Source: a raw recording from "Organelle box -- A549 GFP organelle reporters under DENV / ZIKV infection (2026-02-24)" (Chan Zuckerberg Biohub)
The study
Live A549 human lung adenocarcinoma cells, each well carrying one GFP-tagged organelle marker, were imaged in 3D every 6 h on a spinning-disk confocal, either uninfected (two wells) or infected with dengue or Zika virus. With this marker there are 9 Zika fields (D5), 9 dengue fields (C5) and 17 control fields (A5, B5).

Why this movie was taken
It is one of many fields in a systematic organelle and infection collection, not picked for an event. Condition: Zika virus. Left: GFP-tagged RAB11A, a recycling endosome marker, as a maximum projection that may not span the cells' whole depth; gamma 0.7, fixed contrast, brightest parts can saturate. Right: label-free phase of the same field, one plane. Scale 0.352 µm per pixel. Only 4 frames, at 0, 6, 12 and 18 h after the first; filming began a few hours after virus was added, dose not given. No channel reports which cells are infected. Cells can move, divide or detach unseen between frames. Bleaching, drift and focus are uncorrected. Fields of one well may overlap and are not independent replicates.

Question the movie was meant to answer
Do RAB11A-GFP distribution and brightness, or cell shape and number, change over 18 h in a Zika-exposed well, and how does this compare with uninfected and dengue wells?

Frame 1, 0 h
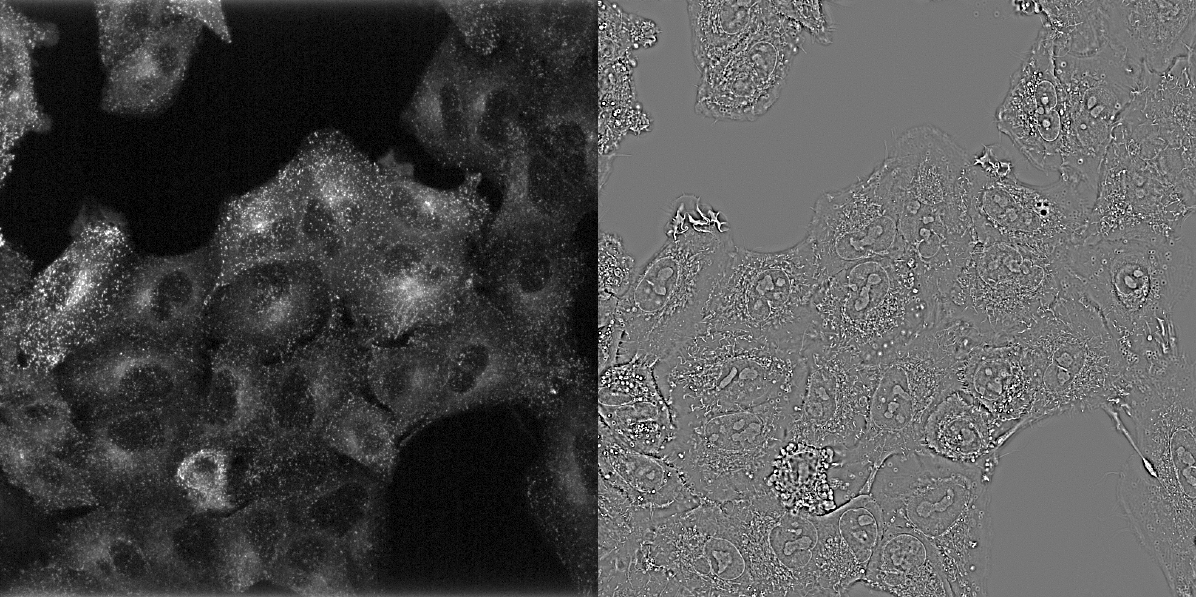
A549 cells, an epithelial line from a lung tumour, are growing here as a partly joined sheet with open gaps. RAB11A is a small GTPase that cycles between cytosol and recycling-endosome membranes. In its GTP-bound form it recruits adaptors and motors that return internalized receptors and adhesion proteins to the plasma membrane. Its vesicles typically gather around the centrosome and travel outward along microtubules. Zika virus enters by endocytosis and replicates on ER membranes. In other cells, dengue particles ready for release were found in membranes carrying Rab11, the transferrin receptor and the autophagy protein LC3 [PMC7564011], so the experiment asks whether infection disturbs this traffic.

At this first time point the recycling system looks organized: many cells hold a juxtanuclear concentration of RAB11A-GFP, diffuse in some and tighter in others, plus scattered puncta, while nuclei exclude most of it. Expression varies widely between neighbours. A bright elongated cell at the gap margin has a long cluster beside its nucleus and many puncta at both ends, and one end carries folded, ruffle-like membrane in phase, which may reflect delivery to a moving edge. Most cells are flat with intact nuclei and clear nucleoli. One compact, coarsely granular cell with a bright ring of signal already has a rim of small rounded blebs, so it is probably degenerating, but a single cell cannot implicate Zika. Which cells are infected is unknown, and no earlier baseline exists.

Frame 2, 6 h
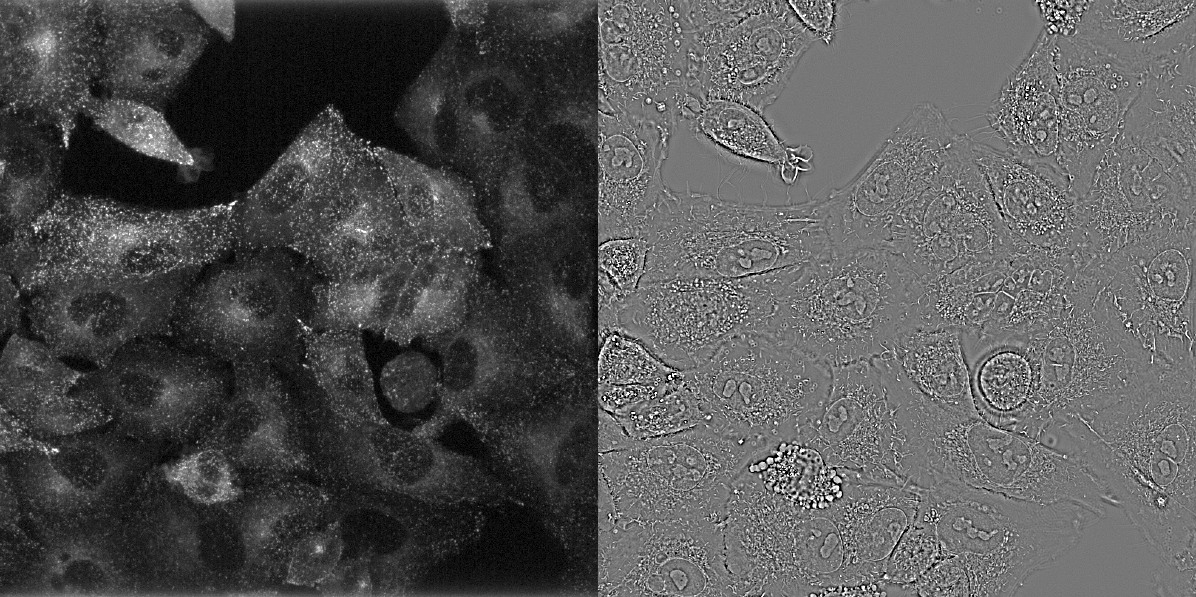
The sheet is spreading, moving and probably dividing, with no general collapse of RAB11A traffic. Cells have covered about two-thirds of the lower gap and narrowed the upper one by about 40%. The bright, puncta-rich marginal cell, probably the same one as before, has lost its ruffle and now lies along the gap edge; RAB11A-GFP puncta cluster at the tip touching its neighbour, perhaps where recycled adhesion proteins are delivered. A spindle-shaped cell in the gap ruffles at one end, suggesting migration; its stronger diffuse signal may partly reflect thickness.

Inside the sheet, a cell that had one large nucleus and one juxtanuclear cluster has been replaced by a mirror-image pair. Two lobed nuclei face each other across a puncta-lined border, and each has its own RAB11A cluster on the outer side. This is the pattern expected of two daughters that have each inherited a centrosome and rebuilt a recycling compartment, although the mitosis fell between frames.

Beside them another cell has become a smooth sphere about 19 µm across, drawn away from its neighbours, with dispersed RAB11A-GFP and no juxtanuclear focus. This is probably mitotic rounding, though chromosomes are not resolved and detachment is possible. The granular cell remains in place and keeps its blebs, favouring degeneration over division. Most neighbours keep juxtanuclear signal and clear nucleoli, so a widespread Zika effect is not apparent yet.

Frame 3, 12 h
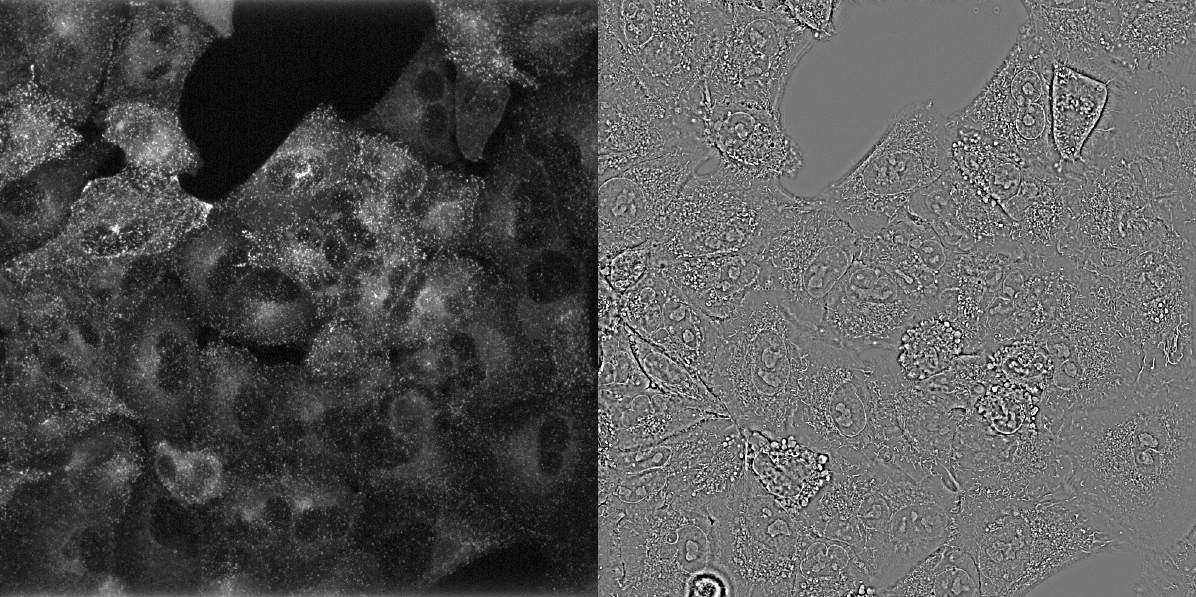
Cell damage is spreading to more of the sheet while its healthy parts keep closing the gaps. About five cells are now compact, coarsely granular or blebbed, against one or two at 6 h. They include a blebbed cell near the upper gap that still shows a nucleus and nucleoli. Another cell nearby has pulled in to a thick-edged, angular shape with dim, smooth RAB11A-GFP.

The smooth sphere is gone. At its site lie two dim granular cells, side by side and bearing blebs; they could be daughters that failed to respread, or the sphere and a neighbour dying together, so mitosis remains unconfirmed. A third, brighter granular cell beside them is probably the flat neighbour of the sphere, now contracted. The older blebbed cell is still attached but now angular, which suggests slow degeneration.

RAB11A traffic continues. The bright marginal cell, probably the one followed earlier, has shortened and gathered RAB11A-GFP into a tight focus beside or over its nucleus, yet keeps puncta along its border and at the tip. A gap-edge neighbour has a larger, strand-like cluster over its nucleus. These are probably pericentrosomal recycling compartments. Equally small foci were present in other cells at 6 h and occur in uninfected cells, so infection need not be the cause, although Zika replication vesicles do gather at this microtubule-organizing centre in A549 cells [PMC13288479]. The mirror-image pair remains joined and keeps two clusters. The spindle-shaped cell has probably flattened against the sheet, with only a small ruffled fringe left, as expected of a migrating cell that has made contact. Most of the sheet remains flat with clear nucleoli.

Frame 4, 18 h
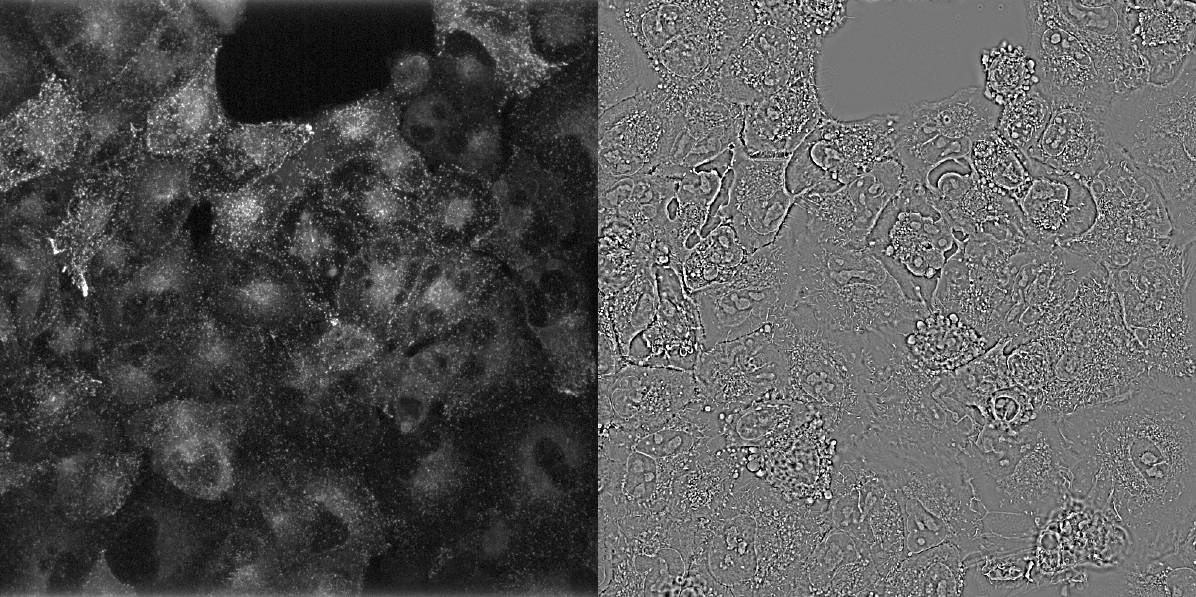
Two processes now run side by side: healthy cells keep closing the gap, while more of their neighbours degenerate. The sheet has advanced into the lower part of the opening, but eight or more cells, including one at the gap edge, have become compact, blebbed or filled with large rounded bodies, and others have thick, contracted borders. Three uninfected fields at the same time have closed their gaps too, yet remain almost entirely flat, with at most an isolated blebbed cell. Crowding and imaging alone therefore do not readily explain this much damage, and a virus effect is plausible. Timing is a caution: reviewed A549 studies place Zika apoptosis mostly from about 48 h after infection [PMC8835863], later than this frame probably is, and no marker shows which cells are infected.

Of the two dim cells at the former sphere's site, one has flattened somewhat and lost its coarse granularity, while the other has shrunk around a dark rounded body. Daughters with different fates remain possible. The large blebs belong to the brighter cell beside them, which was already blebbed at 12 h.

RAB11A traffic persists. The two conspicuous gap-edge clusters of 12 h can no longer be identified; many cells hold broader juxtanuclear clusters, though one cell farther back keeps a small tight focus. Puncta line gap-edge borders and gather at one tip, consistent with continued surface delivery. Intense RAB11A-GFP patches mark the edge and pointed end of a puncta-rich cell among the contracted ones. Uninfected cells also show bright tips, so this need not mean stalled endosomes.

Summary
RAB11A directs recycling-endosome traffic, returning internalized receptors and adhesion proteins to the surface of these A549 cells. At 0 h, many cells held juxtanuclear RAB11A-GFP with scattered puncta, and one was already granular and blebbed. By 6 h the sheet had covered about two-thirds of its lower gap, a spindle-shaped cell was ruffling at the upper gap, one cell had probably divided into a mirror-image pair with a RAB11A cluster each, and another had rounded into a smooth sphere. By 12 h about five cells were granular or blebbed, including two dim cells at the sphere's former site that may be its failing daughters, while tight RAB11A-GFP clusters stood out in two gap-edge cells. By 18 h the lower gap was nearly gone and the upper one had shrunk to about a quarter of its starting area, yet eight or more cells were blebbed, contracted or filled with rounded bodies. The daughter pair stayed flat, and border puncta and juxtanuclear clusters persisted in surviving cells, so recycling compartments remained organized while damage spread through a subset of the sheet.

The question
RAB11A-GFP changed little overall. Its mean over cell-covered area at 18 h was within about 2% of the start, against falls of about 1 to 10% in three uninfected fields and a rise of about 5% in one dengue field, with bleaching uncorrected. A second field of the Zika well fell about 15%, so no consistent virus effect on brightness appears. Tight foci and bright cell tips came and went locally and also occur in uninfected fields. Cell shape changed clearly. Coarsely textured area in phase, a rough measure of granular, blebbed and contracted cells, rose from 14 to 30% of the cell area here and from 14 to 24% in the second Zika field, which had fewer blebbed cells. It fell to 6 to 9% in the three uninfected fields and rose only from 7 to 9% in the dengue field. Open area fell from 28 to 6% here, but uninfected sheets closed their gaps as well. The change in cell number is uncertain, because migration, spreading and division contribute. Greater damage in the Zika-exposed well is therefore supported in these few fields, but one well per virus, field-to-field variation and unmarked infection leave the cause unproved.

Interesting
1. Some cells at 18 h have large, smooth, rounded or crescent-shaped areas beside their nuclei, a pattern not evident in the uninfected fields compared. ER-derived vacuoles are reported in Zika-infected cells [PMC6971992], but a thick cell body pulling back over thin cytoplasm could look similar; the areas sampled keep RAB11A-GFP signal above the empty gap, which a projection through overlying cytoplasm would also give. Confidence is low. Stain for viral envelope protein, double-stranded RNA and an ER marker, with depth sections.

2. The granular, blebbed cell seen at 0 h probably stays attached and keeps a ring of RAB11A-GFP through 18 h. This suggests slow degeneration rather than rapid lysis, and it began before filming. Confidence is moderate for persistence and low for mechanism. Image every 10 minutes with caspase-3/7 and membrane-permeability reporters.

3. A probable division between 0 and 6 h leaves two cells with RAB11A clusters on the outer sides of facing nuclei, and the arrangement lasts to 18 h. The cells may hold their centrosomes away from the shared border. Confidence is moderate for division and low for what fixes the polarity. Track a centrosome marker with RAB11A every few minutes in infected and uninfected sheets.

